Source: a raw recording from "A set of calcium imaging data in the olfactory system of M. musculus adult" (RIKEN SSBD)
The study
In vivo two-photon GCaMP imaging of the adult mouse olfactory system, comparing activity during nasal airflow (natural breathing, artificial sniffing or continuous flow) and during odors at several dilutions. The collection covers sensory neuron cell bodies, their axon terminals in glomeruli, and mitral/tufted cells.

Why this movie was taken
It is one trial of a series; the stimulus is an increase in nasal airflow (rates unknown), and companion trials use odors such as benzaldehyde. It films olfactory bulb glomeruli; that the signal is from mitral/tufted cell dendrites is inferred. GCaMP variant and genotype are not given. Artificial sniffing runs at one cycle per 0.6 s (inferred). Stimulus times are not recorded; onset at about 43 s is inferred from other sampled trials. Both panels show the same 485 x 24 µm strip. Top: gray fluorescence. Bottom: dF/F against the 36-41 s mean, blurred (black no change; red, yellow, white increasing; blue, cyan decreasing). The 267 frames, 0.105 s apart, each average 3 scans and cover 36.0-63.9 s of a 70 s recording. There is no motion or bleaching correction, so movement or drift can mimic signal. The trial was not chosen for its content and may be uneventful.

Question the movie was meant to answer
Does calcium signal in this strip change when nasal airflow is increased, and if so when, where, and with any relation to the sniff cycle?

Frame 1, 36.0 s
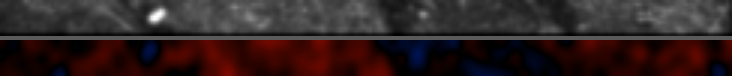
Olfactory sensory neurons in the nose send their axons to the bulb, where those expressing the same receptor converge on a glomerulus and release glutamate onto the dendritic tufts of mitral and tufted cells. Local periglomerular and short-axon cells adjust that transfer, partly through inhibition. GCaMP brightens when calcium enters through synaptic receptors and voltage-gated channels, so here it probably reports excitation of mitral/tufted dendrites. In other work, sensory neurons respond to air flow as well as odor, to a degree that depends on their receptor, and clean airflow drives about half of glomeruli (reviewed in PMC13116878). Each inhalation can therefore drive some glomeruli even without odor. The experiment asks whether stronger flow increases that drive, and in which glomeruli.

The strip shows broad, finely textured neuropil, probably parts of several glomeruli, separated by two darker gaps that may be interglomerular tissue or vessels. One compact, very bright body could be a heavily labelled soma, but its identity is uncertain.

The tissue is at rest, within the baseline window and before the inferred onset. The large region between the bright body and the central gap is about 8% above its baseline mean and the tissue beyond the second gap about 5% above, while neuropil between the two gaps is at or slightly below its own. This weak elevation could be one phase of sniff-locked input, spontaneous activity or drift; a single frame cannot separate them.

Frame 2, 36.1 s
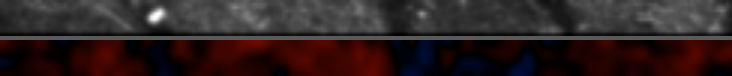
The glomerular neuropil stays in its resting state, with no new response in this tenth of a second, about a sixth of the inferred sniff cycle. The large region and the tissue beyond the second gap remain about 4-7% above their baseline means, and neuropil between the gaps stays at or slightly below its own. Because the same broad regions hold their sign in two successive frames, the pattern is probably not pure frame-to-frame noise. GCaMP typically takes hundreds of milliseconds to decay, so calcium from a recent inhalation could linger this way, but slow drift of the tissue would look the same.

The small patch of neuropil beside the very bright body slips back toward baseline, but this dip is no larger than the flicker elsewhere in the strip, so it is not evidence of local inhibition. Only a rise and fall repeating about every 0.6 s would tie the weak elevation to sniffing.

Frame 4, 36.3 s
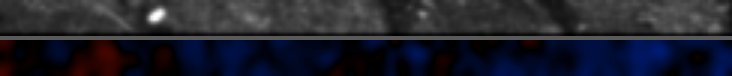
The glomerular neuropil loses its weak elevation within about 0.2 s and ends slightly below its baseline mean almost everywhere. The tissue beyond the second dark gap crosses first, and the large neuropil region beside the bright body follows about a tenth of a second later. Only a patch on that body's other side stays clearly above baseline.

A fall this fast argues against the slow drift I suggested earlier. It could be the trough between inhalations: sensory axons release less glutamate, calcium influx into the mitral/tufted dendrites drops, and pumps and buffers clear the remainder. A 0.2 s fall would fit within a 0.6 s sniff cycle. However, because the drop is shallow and spans several probable glomeruli, a small breathing- or pulse-related shift in focus could also explain it. The staggered timing is too close to flicker to read as glomerulus-specific. A rebound within the next few tenths of a second would favour a cycle, though breathing movement could share that rhythm.

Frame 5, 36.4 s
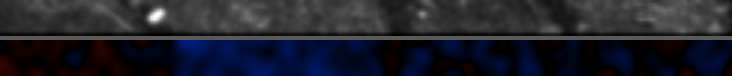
The probable glomeruli now part ways. The large neuropil between the bright body and the central gap sinks further and more uniformly below its baseline mean, while the tissue beyond the second gap, which fell first, is already back near baseline. The low zone stops abruptly close to the bright body and at the central gap, so this neuropil behaves as one unit. At about 145 µm across, it is wide for one glomerulus, whose median effective diameter is about 78 µm (PMC12686850), so it may be a large or elongated glomerulus or two neighbours cycling together. Its mitral/tufted dendrites would lose calcium together if they share input from one set of sensory axons, or from sets with similar sniff timing.

My earlier dismissal of the staggered timing as flicker now looks too strong, since the region that led the fall also leads the recovery. In other work, glomeruli differ in their latency and phase within a sniff, which could explain this offset. A simple whole-field dimming fits less well, but a focus shift acting unevenly on differently structured tissue remains possible. The changes are still shallow, and only repetition near 0.6 s would support sniff coupling.

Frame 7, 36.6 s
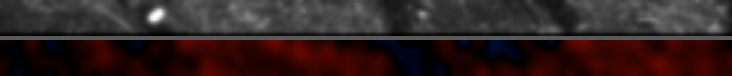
The glomerular neuropil rebounds, as a sniff-locked cycle would predict. The large region between the bright body and the central gap climbs from its trough to about baseline in a tenth of a second, then above it in the next. The tissue beyond the second gap is already rising along its near edge at the midpoint, so it again seems slightly ahead. If this is neural, a fresh inhalation has probably driven sensory axons to release glutamate, and calcium has entered the mitral/tufted dendrites faster than it is cleared.

The high, low, high sequence since 36.0 s fits a period near 0.6 s. Neuropil just past the central gap stays slightly low through the highs and lows alike, so it is not swinging in opposition to the large region. The neuropil beyond the bright body does not share the swing either. Both observations argue against uniform brightness changes, and a sideways shift should have paired bright and dark borders. Still, this is one shallow cycle, and breathing-related focus movement could share its rhythm.

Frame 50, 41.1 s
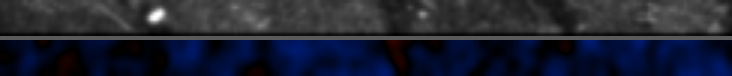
The glomeruli remain in their resting rhythm, with no sign yet of a flow response. The drop from high to low across this interval is only a difference in phase: in the latest cycle the neuropil dips, rises above its baseline mean near 40.8 s, and is low again by 41.1 s. Cycles of about 10% from trough to crest recur every 0.60 s through the interval. This is the repetition near 0.6 s that I asked for, so the coupling to sniffing is now more credible, probably as pulsed sensory-axon glutamate followed by calcium clearance. The very bright body hardly pulses with the neuropil, so movement explains the rhythm less well.

The tissue beyond the second gap starts upward before the large region in the latest cycle, but both crest at 40.8 s. Over the resting cycles its lead averages only about 0.02 s, much less than one frame, so different sniff latencies between probable glomeruli are possible but small. The neuropil on the bright body's far side still barely joins the swing and stays mostly at or slightly below baseline, perhaps through slow bleaching or drift. This gives the resting cycle against which stronger airflow can be judged.

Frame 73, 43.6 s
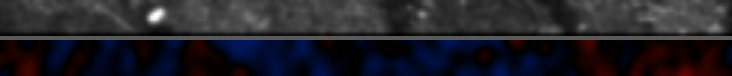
The glomeruli complete another sniff-like cycle around the inferred airflow onset, without a clear sustained response. Neuropil in the large region and beyond the second gap climbs from its trough at 42.9 s to a shared peak at 43.2 s, then falls back to about baseline by 43.4-43.5 s. By 43.6 s the tissue beyond the second gap is rising again while the large region is still low, so a small lead recurs. The neuropil between the two gaps stays near or below baseline throughout, so it may belong to a glomerulus with little airflow drive.

If stronger flow has begun, I would expect added sensory-axon glutamate to enlarge the peaks or keep calcium from clearing fully between sniffs. The newest trough is shallower than the one before, but one cycle cannot establish that. Rises and falls are about equally steep in the resting cycles, as a smooth periodic drive sampled every tenth of a second can produce, so the symmetry does not by itself point to movement. Neuropil between the gaps and beyond the bright body stays nearly still, which favours a signal confined to certain glomeruli.

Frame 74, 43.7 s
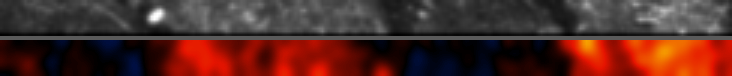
The glomeruli now respond far more strongly than in any earlier cycle I described, probably to the first inhalation under increased airflow. Within about a tenth of a second, neuropil beyond the second gap jumps from slightly above baseline to about 29% near the gap and 40% deeper in, the largest rise so far. The large region near the bright body goes from just below baseline to about 19%.

Stronger flow probably recruits more sensory axons or synchronizes their firing, so a larger glutamate pulse drives calcium into the mitral/tufted dendrites faster than it is cleared. The steep climb comes about 0.6 s after the previous cycle's climb, so the response begins on the expected sniff and not between sniffs.

Neuropil between the gaps and beyond the bright body stays near baseline, so the drive appears selective. The neuropil also brightens directly while the bright body holds its place, making sideways movement a poor explanation, though a focus shift remains possible. Whether the response lasts is not yet known.

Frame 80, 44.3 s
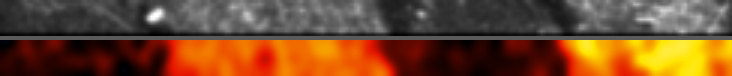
The glomeruli now hold calcium above rest between sniffs, the sustained response missing at 43.6 s. Both driven regions crest at about 43.9 s, the large region near 66% and the deep tissue beyond the second gap near 82%; the large region holds its crest for one frame longer. Both decline until 44.2 s but stay about 40-60% above baseline, then rise again by 44.3 s, more strongly beyond the second gap, so its small lead persists.

Stronger airflow probably makes sensory axons release more glutamate on each inhalation, and the next pulse arrives before mitral/tufted dendrites clear their calcium and GCaMP releases it. A rise this large that stays up between pulses, with the bright body almost still, weakens the movement explanation.

The response ends sharply at the gaps and near the bright body, as expected if glomeruli receive separate receptor-defined inputs. Neuropil between the gaps rises only faintly, to about 12%, perhaps from weak input or out-of-focus light. One small spot there, beside the second gap, rises further to about 36% at the crest. A small round spot inside the large region responds less, possibly a soma or vessel.

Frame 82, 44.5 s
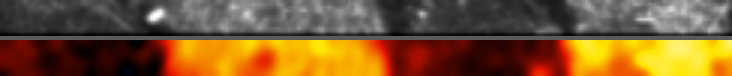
The glomeruli take a second enlarged pulse of excitation on top of the calcium left from the first. The large region makes most of its climb by 44.4 s and then levels off, while the neuropil beyond the second gap, already high at 44.3 s, gains only a little more. This crest comes about 0.6 s after the one at 43.8-44.0 s, so the response probably combines a raised baseline with continued sniff locking. Each inhalation would renew sensory-axon glutamate release before the mitral/tufted dendrites have cleared their calcium.

Neuropil between the gaps also brightens weakly, mainly beside the central gap and at a small spot near the second gap that matches a faint structure in the fluorescence. Both last for two frames. They could be weakly driven dendrites or periglomerular processes, or out-of-focus light from the active neighbours. Tissue beyond the bright body still hardly responds, so the airflow drive remains selective.

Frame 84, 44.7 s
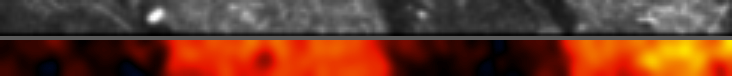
The glomeruli enter the falling phase of their second enlarged sniff cycle, probably because sensory-axon glutamate release ebbs between inhalations and mitral/tufted dendrites clear calcium faster than it enters. The decline runs through both frames and leaves the neuropil well above rest, so the sustained part of the airflow response persists. The large region dims almost uniformly, as expected if its dendrites share one receptor-defined input. Beyond the second gap, the near neuropil fades to a similar level of about 40%, while the deeper patch stays highest near 60%. That patch may receive stronger input or belong to a separate glomerulus.

Between the gaps, the weak rise largely disappears. The spot near the second gap drops to half its crest value by 44.6 s, while its active neighbour keeps more than 80% of its own. Out-of-focus light should have faded alongside that neighbour, so it fits this spot poorly. The spot brightened at both enlarged crests so far, which makes noise unlikely too; a small process or cell with its own brisk, sniff-locked calcium is likelier. The small round spot in the large region falls with its surroundings but stays lower, still consistent with a soma or vessel.

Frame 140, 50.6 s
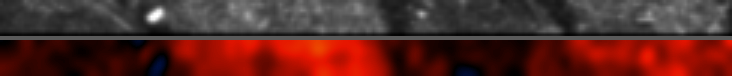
The glomeruli still follow the sniff cycle, but their airflow response has adapted to less than half its early size, or the flow has eased. The decline since 44.7 s is gradual, with a time constant of about 2-3 s. In the latest cycle calcium bottoms out at 50.2 s, climbs steeply to a crest near 50.5 s and is falling by 50.6 s. Trough neuropil is still about 8-14% above rest, far less than the 40-60% between the first enlarged pulses, so the sustained part has shrunk more than the pulses.

In this cycle the near tissue beyond the second gap falls below the large region and the deeper patch only matches it, although that patch was still ahead one cycle earlier. One crest is weak evidence that glomeruli adapt to different degrees. Bleaching alone fits poorly, because weakly driven neuropil stays near baseline. Calcium feedback desensitizing the sensory neurons' cAMP cascade, or inhibition of glutamate release from their axons, could weaken the input. In other work, glomerular habituation after a 30 s odor arose mainly in the periphery (PMC4585128).

The spot beside the second gap brightens again with the crest, as expected of recurrent local activity. Paired bright and dark edges on the bright body reveal a slow shift of under 1 µm, so movement may contribute to fine detail.

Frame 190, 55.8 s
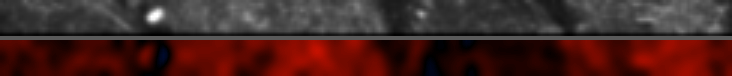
The glomeruli keep strong sniff-locked pulses while the remaining calcium between them shrinks further, from about 8-14% above rest near 50 s to about 4-7%. Both driven regions crest at 55.2-55.3 s, near 28% in the large region and 17-24% beyond the second gap, then fall almost to baseline by 55.6 s. The pulse at 55.8 s has reached only about half that crest in the large region. The tissue beyond the second gap leads on average by about 0.03 s through the response, less than one frame but consistent from cycle to cycle, so small sniff phase differences survive the adaptation.

Clearance within about 0.3 s means slow GCaMP decay is a weaker explanation for the raised early troughs than I suggested; sensory axons probably also kept releasing glutamate between inhalations. That tonic input may since have faded through sensory-neuron adaptation or presynaptic inhibition, or the flow may have eased.

The neuropil beyond the bright body, quiet until now, brightens broadly by up to about 14% around 53.5 s and subsides within about a second. It could be a brief recruitment of that glomerulus or a focus change. Neuropil between the gaps dips only 1-2% below baseline at 55.5-55.6 s, too little to read as inhibition. The spot beside the second gap brightens again with its neighbour's crest, supporting recurrent signal.

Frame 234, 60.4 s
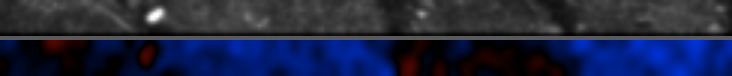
The airflow response ends in this interval, leaving calcium in the driven glomeruli below the pre-stimulus mean. After the half-sized pulse at 55.8 s, the tissue beyond the second gap drops below baseline by 56.2 s and the large region by 56.6 s. By 60.4 s both have stayed low for more than 3 s, about 9% down in the large region and 10-13% beyond the second gap. The sniff cycle continues within this low state at about 5-7% from trough to crest, roughly half to two-thirds of its resting size; the latest crest, near 60.0-60.1 s, stays below baseline. The lead beyond the second gap has become very small.

Flow probably returned to its lower rate near 56 s, about 12 s after the response began. Adapted sensory neurons would then release less glutamate than before the step, and lingering inhibition by local interneurons could suppress mitral/tufted dendrites further. Uniform bleaching fits poorly, because neuropil between the gaps stays near baseline and even rises slightly at the small crest. In a companion odor trial of this field, the large region stayed slightly above baseline at this time, but the tissue beyond the second gap ended about 6% low after being barely excited. Slow loss of signal may therefore add to the undershoot there, though odor-evoked inhibition could also have lowered it in that trial.

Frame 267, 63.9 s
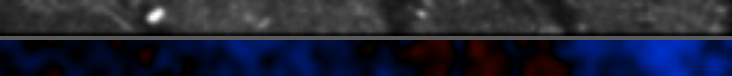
The driven glomeruli have regained a clearer sniff-like cycle after the airflow response, but their mean calcium has not fully recovered. Both regions are low at 63.3-63.4 s. By 63.7 s the large region reaches baseline, slightly above it near the central gap, for the first time since the response ended, before sinking again by 63.9 s. This crest is fuller than the one before 60.4 s, so mitral/tufted dendrites are probably still receiving pulsed glutamate while adaptation or interneuron inhibition wears off.

The tissue beyond the second gap rises and crests with the large region at 63.6-63.7 s, too closely for a lead to be read. Its deeper patch, among the strongest responders at onset, stays about 8% below baseline even at the crest, as if suppression were greatest where drive had been strongest. That patch also ended about 5% low in a companion odor trial that barely excited it, so bleaching, drift or odor-evoked inhibition there leaves only part of this deficit to be explained by the flow response. Neuropil between the gaps stays near or slightly above baseline, which argues against uniform dimming. The bright body's edge also flickers during this cycle, so movement may contribute to fine detail in these small swings, more than to the large, region-specific airflow response.

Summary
Olfactory sensory axons sharing a receptor converge on a glomerulus and excite mitral/tufted dendrites, the probable source of this GCaMP signal. From 36.0 to about 43.6 s, two regions cycled around rest by about 10% every 0.6 s: the large region beside the bright body and the tissue beyond the second gap. At 43.7 s, on the expected sniff, calcium rose abruptly in the same two regions. Probably, stronger airflow recruited or synchronized mechanosensitive sensory neurons, so each inhalation released more glutamate.

The response peaked at 43.9-44.5 s, near 65% in the large region and 85-90% in the deepest tissue beyond the second gap. It then eased with a time constant of about 2-3 s to a lower, strongly pulsed plateau, consistent with sensory adaptation or presynaptic inhibition. Calcium between pulses fell from 40-60% above rest to about 5% by 55.6 s, while the pulses shrank much less. The response ended near 56-57 s. The driven regions then stayed about 9-13% below baseline with smaller cycles, and only the large region touched baseline again, at 63.7 s. Tissue between the gaps responded little, apart from a small spot beside the second gap. Tissue beyond the bright body also responded little, apart from a brief rise of up to 14% near 53.5 s.

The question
The movie answers most of it. Calcium rises at 43.7 s and stays high for about 12-13 s in two driven regions, while their neighbours barely change (43.7 and 50.6 s frames). The kymograph, through the large region, shows the step, the decline to a plateau and the later undershoot. Its stripes repeat every 0.60 s before, during and after the response, which supports coupling to the inferred sniff cycle.

A companion benzaldehyde trial of the same field supports separate glomeruli. There, tissue beyond the bright body responded strongly and tissue beyond the second gap hardly at all, so the weak flow response beyond the bright body is selectivity and not dead tissue. The same resting cycles, of the same size, appeared in the same two regions.

Airflow as the cause remains an inference, because neither flow nor sniffing was recorded. Sideways movement does not explain the cycles: they scale the neuropil's brightness, while the bright body barely pulses. The field drifts slowly by under about 1 µm. Small focus changes cannot be fully excluded.

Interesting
1. The undershoot lasts about 7 s, and at 63.9 s it is deepest in the far patch that responded most at onset. Adapted receptors or lingering interneuron inhibition could cause it. In the companion trial that patch also ended about 5% low after little excitation, but the large region did not, so some of the far patch's deficit may be bleaching, drift or, in that trial, odor-evoked inhibition. Confidence is moderate in the signal and low in the mechanism. Test with recorded flow, a structural reference dye, axon-terminal imaging and GABA-B blockade.

2. The same regions that cycle at rest are the ones that respond to stronger flow, while a neighbour that responds to benzaldehyde does neither strongly. Airflow sensitivity may thus belong to particular glomeruli and be readable from their resting sniff rhythm. Confidence is moderate, from two trials of one field. Test with graded flow across many receptor-identified glomeruli. Different adaptation rates are not established: the regions converge only modestly, by an amount slow drift could produce.

3. The calcium held between pulses faded much more than the pulses did, so tonic and phasic drive may adapt separately. Confidence is moderate. Tissue beyond the second gap also leads the large region by about 0.02 s at rest and 0.03 s during the response, consistently but well below one frame. Confidence in glomerulus-specific phase is low to moderate. Test with faster imaging, varied sniff rates and continuous flow.

